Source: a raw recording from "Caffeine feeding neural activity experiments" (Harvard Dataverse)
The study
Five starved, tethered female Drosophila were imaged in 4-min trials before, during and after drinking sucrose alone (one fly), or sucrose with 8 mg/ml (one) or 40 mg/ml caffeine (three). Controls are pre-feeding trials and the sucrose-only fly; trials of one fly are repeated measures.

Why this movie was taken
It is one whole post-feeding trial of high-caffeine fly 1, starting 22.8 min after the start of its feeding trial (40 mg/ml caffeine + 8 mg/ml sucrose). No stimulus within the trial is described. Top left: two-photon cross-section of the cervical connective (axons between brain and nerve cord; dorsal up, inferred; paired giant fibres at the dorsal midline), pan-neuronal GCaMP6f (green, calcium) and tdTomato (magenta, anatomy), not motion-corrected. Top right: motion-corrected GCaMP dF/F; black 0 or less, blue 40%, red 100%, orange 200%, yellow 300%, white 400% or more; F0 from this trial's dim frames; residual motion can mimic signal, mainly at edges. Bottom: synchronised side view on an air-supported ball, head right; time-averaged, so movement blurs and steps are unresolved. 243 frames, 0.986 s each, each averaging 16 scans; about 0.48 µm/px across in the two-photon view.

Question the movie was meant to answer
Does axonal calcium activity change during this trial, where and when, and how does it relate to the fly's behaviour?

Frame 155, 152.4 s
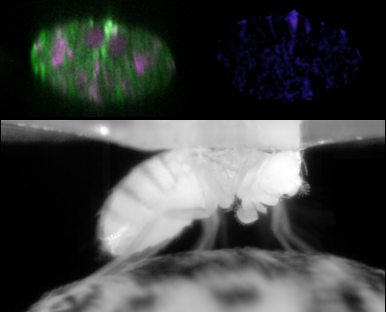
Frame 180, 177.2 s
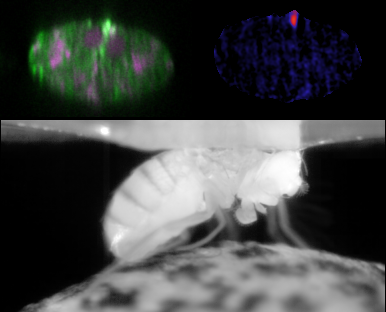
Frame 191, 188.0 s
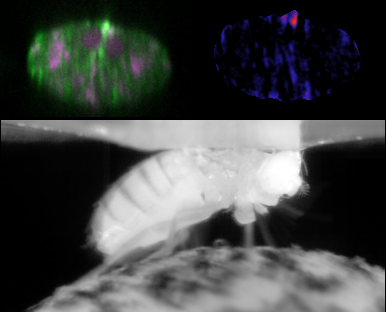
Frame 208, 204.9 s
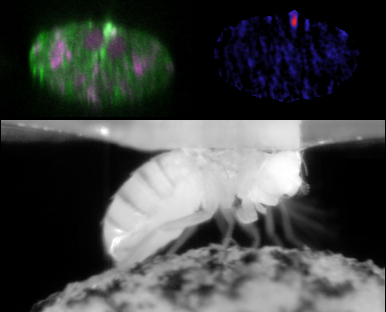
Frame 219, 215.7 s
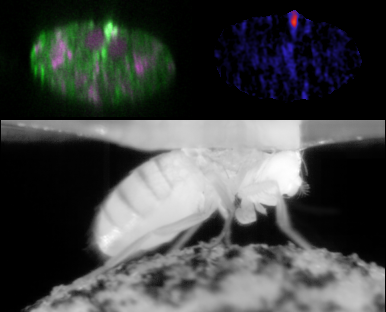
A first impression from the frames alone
The hind leg adopts a lasting trailing posture across the abdomen as ball-driving declines. Seen: before about 145 s the hind legs are mostly smeared under the abdomen. From 150.4 s a hind-leg segment is resolved lying along the flank, with the distal leg reaching back toward the ball, and it recurs in nearly all later views. A dark notch is also exposed near the leg base and abdominal joint from about 163-170 s. The notes mentioned the leg only at 150 s and did not follow it. The change begins as walking wanes and as the dorsal-midline signal is settling into a compact spot. Inference: a long-held stance, reduced hind-leg stepping, stiffness or a caught foot. Steady leg-proprioceptor input could then contribute to the tonic axonal signal, or drug-related motor rigidity could drive both. The coincidence in time proves none of these.

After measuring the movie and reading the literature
A hind leg drops back before walking stops
In one trial of one fly, about 25 minutes after it was offered a very high dose of caffeine, the near-side hind leg went within a few seconds from its usual raised-knee position to trailing along the belly and mostly stayed there, while the ball kept turning for another 35-40 seconds.

This is one event in one leg of one fly, and its cause is untested: the raw multi-camera videos, this fly's other trials and other late high-caffeine trials with behaviour were not available.

The first reader saw a real change. Before about 148 s, where the near hind leg is resolved, it makes the usual inverted V, with the knee high on the flank. At 149.9 s the knee is falling, and by about 154 s the femur lies along the belly with the foot behind. It mostly stays so to the end, about 85 s, with partial bends near 174-180 and 185-188 s.

A shadow line beside the femur is present in 77 of 86 frames from f158 and in 5 of 152 before f153. Time-averaging does not explain this. At equal ball sharpness the line remains common late and rare early (for example 17 of 23 against 0 of 23), and averaging ten frames together still leaves it in 5 of 8 late means and 0 of 15 early ones. Averaging could hide a brief early episode. Head and tether do not move.

Some measurements speak against a stronger claim. Movement in the femur region does not fall until about f194, so the leg is held but not rigid. The silhouette steps at the leg base but hardly at two neighbouring columns. The dark notch is intermittent and also occurs in an unfed fly. That fly shows brief near-horizontal femurs too, as does this fly at f2. None of three other flies with a behaviour view holds the posture lastingly.

The reader's timing needs correcting. The ball slows only slightly at the switch and clearly at 189-190 s, 35-40 s later, so some other legs go on driving it. The link to the midline axons is not supported: their largest step is near 86 s, the mean is 25.9% before and 28.4% after the switch, and the signal does not follow the leg's small movements. A later contribution, or one drug effect on both, remains possible.

The source paper, the nearest I opened, reports an overall rigid pose with micromovements during waves after 29 min, and no recovery. My best reading, inferred, is an earlier one-leg stage of that decline. A mechanically fouled leg is the main rival; fatigue has no control in this fly. What remains new is a single-leg onset before walking stops and without a wave. Supplementary Movie 13 could not be seen and might show it.

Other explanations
1. Leg mechanically fouled or blocked (debris, the other hind leg, the low abdomen, or a foot slipped off the back of the ball). FOR: foot lies at or behind the abdomen tip; abdomen touches the ball, with material left on it at f26-28. AGAINST: a foot glued to the ball is unlikely, since the ball still rotates f153-190. 0.28.
2. Ordinary resting, slow-walking or abdomen-directed posture. FOR: brief near-horizontal femur positions in the unfed fly and at f2. AGAINST: none lasting in 3 other flies; ball-matched earlier frames lack it. 0.12.
3. Fatigue or decline unrelated to caffeine in an implanted, starved fly. FOR: no late control for this fly. AGAINST: the sucrose fly at 31 min walks and stands knee-high, but that is one fly. 0.12.
4. Visibility or averaging artefact. AGAINST: matched-sharpness and extra-averaging tests, resolved V before, silhouette step. 0.03.
Separate question, not exclusive: does leg input drive the midline signal? Against: the signal's largest step is about 65 s earlier, no step at the leg change, no correlation with shadow position (rho -0.02, p=0.85, n=73). As the cause of the rise, under 0.05; a small later contribution to the growth from about 30% to 49%, or a common drug cause, is not excluded.

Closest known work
PMC9411199 (opened), the nearest: same data; held pose with small movements in high-caffeine flies. Differs: after 29 min, whole body, with large waves. Left as new: one leg, about 25 min, with the ball still turning and no wave - in 1 fly.
PMC13009157 (opened at passages): front-leg hair-plate neurons with sustained calcium at an extreme coxa position that drive posterior leg posture. Relevant to the proprioception idea; differs in leg, recording site and absence of drug.
PMC6377601 (abstract only): honey bees with lasting locomotor deficits after a diamide that releases calcium from stores in muscle cells. A lead for a muscle cause only; no caffeine, no leg posture.
PMC7752136 (abstract only): central neurons encoding femur-tibia angle and mediating tibia posture; no drug.

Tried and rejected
Blur or averaging as the cause: tested at matched ball sharpness and with 3-, 5- and 10-frame means, rejected. Camera or tether shift: rejected. Leg change as trigger of the midline rise: rejected on timing. Leg change as a result of the ball stopping: rejected, the clear ball change is 35-40 s later, though slight slowing coincides. Foot stuck to the ball: unlikely, ball rotates. 'Frozen' leg: rejected, movement in the femur box is not reduced until about f194. 'Never seen in other flies': narrowed to 'not lasting', after finding brief examples. Notch as an independent sign: rejected. Oriented-ray angle: failed, discarded. Opposite hind leg: a strand below the femur from about f193 is probably the far leg, but one view cannot settle it. Searches for caffeine rigidity or hind-leg extension in flies returned nothing closer than the source paper.

